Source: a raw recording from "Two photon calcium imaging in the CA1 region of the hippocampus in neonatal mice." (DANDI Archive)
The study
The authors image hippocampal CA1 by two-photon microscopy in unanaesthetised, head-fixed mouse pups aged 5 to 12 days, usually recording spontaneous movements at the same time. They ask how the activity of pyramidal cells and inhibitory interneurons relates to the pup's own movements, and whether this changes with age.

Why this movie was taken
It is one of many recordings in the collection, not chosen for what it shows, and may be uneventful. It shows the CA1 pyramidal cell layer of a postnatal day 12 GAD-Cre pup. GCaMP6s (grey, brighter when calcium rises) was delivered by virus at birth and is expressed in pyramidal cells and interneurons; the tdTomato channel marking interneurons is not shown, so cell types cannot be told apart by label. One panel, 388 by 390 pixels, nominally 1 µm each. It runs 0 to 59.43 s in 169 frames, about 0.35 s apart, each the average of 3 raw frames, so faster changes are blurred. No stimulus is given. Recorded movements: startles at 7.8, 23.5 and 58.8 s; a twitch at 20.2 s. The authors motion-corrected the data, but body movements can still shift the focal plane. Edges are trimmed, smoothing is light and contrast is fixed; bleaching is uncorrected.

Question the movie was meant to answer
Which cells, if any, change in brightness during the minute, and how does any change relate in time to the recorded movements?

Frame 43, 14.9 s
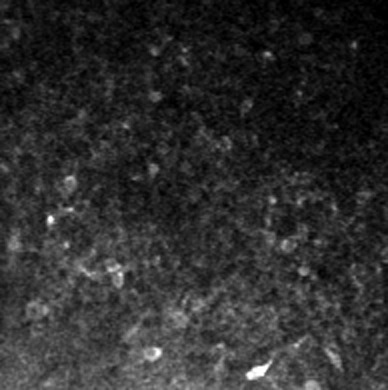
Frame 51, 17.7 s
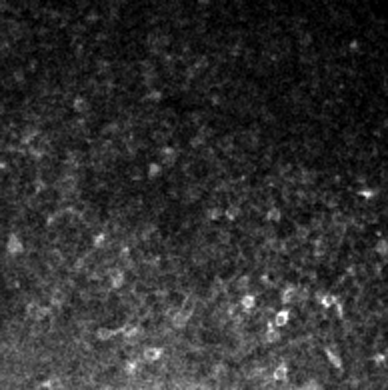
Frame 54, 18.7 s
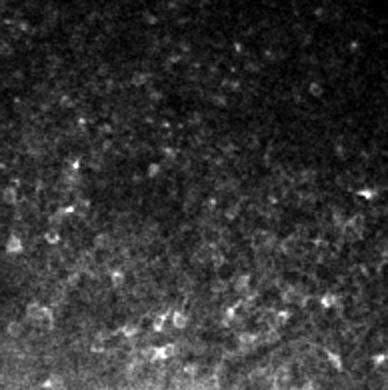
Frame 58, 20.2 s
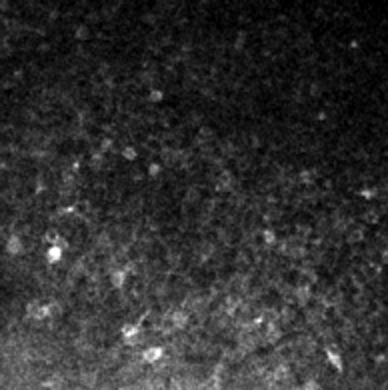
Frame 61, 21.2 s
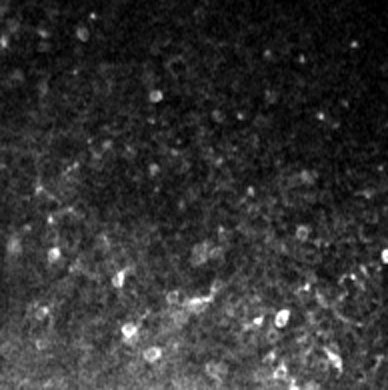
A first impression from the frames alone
A small recurring group holds calcium plateaus while the rest of CA1 falls silent. Seen: subsets of these cells stay bright for 1 to 4 s after the 7.8 s and 23.5 s startles and around the 20.2 s twitch. They do so again near 34, 45 and 54 to 55 s. Elsewhere the active count then drops to a few cells (11.7, 22.6, 26.9, 35.4, 46 and 55.5 s). Known: other work suggests that maturing perisomatic inhibition turns movement-linked excitation into reduced activity at about this age. Inference: these may be interneurons recruited with movement that hold down the layer, or cells that escape a shared inhibition. P12 is near the reported transition, so seeing recruited cells and a lull in one field is valuable. Activity was already falling before two startles, so cause is open.

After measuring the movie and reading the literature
Few cells light up as neighbours fall quiet
In one minute from a twelve-day-old mouse pup's hippocampus, a changing handful of bright cells lit up before the rest of the layer quietened, clearly at three of five joint brightenings, much as the authors already report for inhibitory cells around movement.

Two tests that the interpretation needs cannot be run: the interneuron label is withheld, and nothing was silenced. Three that could be run came out against a special 'silencing' assembly. A split-half search for lull-active cells failed in this movie, 54 other bright sites showed no link to lulls (median r 0.03), and the P11 startle cells did not predict later lulls (p = 0.40).

What is seen is real. In this postnatal day 12 pup, about 29 of 622 detected CA1 sites are active at a time. After the 7.8 s startle six hand-placed sites, five somata and a neurite, brighten for seconds while active others drop to three. Members return at 20.5, 24, 34, 44.6 and 54 s, and several rise again at the last startle. Five of the six lulls named by the first reader are low; 55.5 s is not.

Group brightness precedes the fall by about 1.1 to 1.4 s (r = -0.61, no circular shift as low), also in the distant upper half of the field. Because the sites were chosen by eye, the safer number is r = -0.46 for 14 sites picked only from the first startle. Against moments with the same count and slope, three of five onsets were followed by unusually deep falls, two were not. Averaging and slow indicator decay prevent any claim of direction.

Are the unprompted episodes spontaneous? Image displacement of 0.3 to 0.6 px marks all three startles, and the same direction recurs at 33.3 and 44.6 s, and more weakly at 54.8 s, with the group masked. I infer unlisted movements. The measure misses the twitch and most movements in younger pups, so this is not proof. The displacements are too brief to explain lulls of 2 to 4 s.

The sequence repeats at the one P11 startle (57 to 1 active sites). Activity instead rises after five of six P7 movements, and P9 is mixed. Yet six of seven P11 lulls follow no listed movement, so bursts may simply end in silence; I give that 25%.

The source paper (PMC9363116, opened) already reports the likeliest explanation: after P9 movement lowers pyramidal activity and raises interneuron activity (Fig 3B), and interneuron-pyramidal correlations undershoot in rest (Fig 5C). Large area and resting brightness fit interneurons only weakly. What remains is a single-event illustration in unlabelled cells, plus a hint that the movement list is incomplete.

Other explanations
1. Bursts that end in their own silence, with the group as late followers: about 25%. For: 6 of 7 lulls in P11 and all 5 in the untimed P12 movie have no listed movement; the count was falling before two startles. Against: 3 of 5 onsets beat controls matched for count and slope. It may coexist with the main explanation.
2. Pyramidal cells that escape a shared inhibition: about 10%. Not excluded without the label; the failure of other bright sites fits it as well as a selective interneuron subset.
3. Focal shift: under 5% as main cause. For: sharpness dips and displacement at startles. Against: these last a frame or two, the lulls 2 to 4 s; resting texture stays visible; the upper half of the field shows the relation as well.
4. Neuropil or display contrast: unlikely; counts subtract local background and hold at three thresholds and away from the group.
5. Chance selection: unlikely for the startle-defined sites (0 circular shifts as low), but the failed split-half test means no stable lull-cell assembly is shown.
Could processing produce it? Three-frame averaging (0.35 s) and slow GCaMP6s decay blur onsets, so the 1.1 to 1.4 s lead is uncertain by at least a frame and cannot show direction. Motion correction is not perfect, as the jumps show. The excerpt has its first or an early listed movement at 7.8 s, as do the other four movies with times, so it was probably placed by movement; one minute of about 25 was seen. None of these makes some cells brighten while others fade for seconds.

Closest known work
PMC9363116 (opened, source, nearest): same preparation, layer and age; labelled interneurons rise and pyramidal cells fall after movement, with an undershoot in rest. Left over here: only single-event detail in unlabelled cells, and a probable gap in the movement list.
PMC9762703 (opened, keyword passages): CA1 imaging P3-19, bursts peaking after inhibition emerges; its model needs silencing for burst generation. Shares bursts and silences; mostly under nitrous oxide; no movement-linked interneuron group in the passages read.
PMC11501041 (opened, keyword passages): adult CA1 interneurons are mutually correlated; both classes rise with locomotion. Shares co-active interneurons; differs in age and in the pyramidal sign.
PMC10217913 (search abstract only): somatosensory stimulation evokes early sharp waves in neonatal rats; an earlier, excitatory link.

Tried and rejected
Static-structure correlation as focus index: dominated by activity, dropped. Split-half lull-cell search: 1 of 10 tests beat both nulls at p < 0.01 (P11, second to first half, r = -0.69), and both failed in the main movie. P11 startle cells do not predict later lulls, p = 0.40; of seven P11 somata checked, two (237,84 and 248,279) are re-recruited strongly at 52-58 s. Other bright sites as a control for interneuron identity: negative. Onset thresholds of 0.25 to 0.45 give 5 to 7 or 3 onsets; 29.7 and 42.1 s, found only at low thresholds, show no consistent fall. The automatic detector missed the bottom soma, so a hand-placed trace was used; the table in a check crashed and was redone in a check.

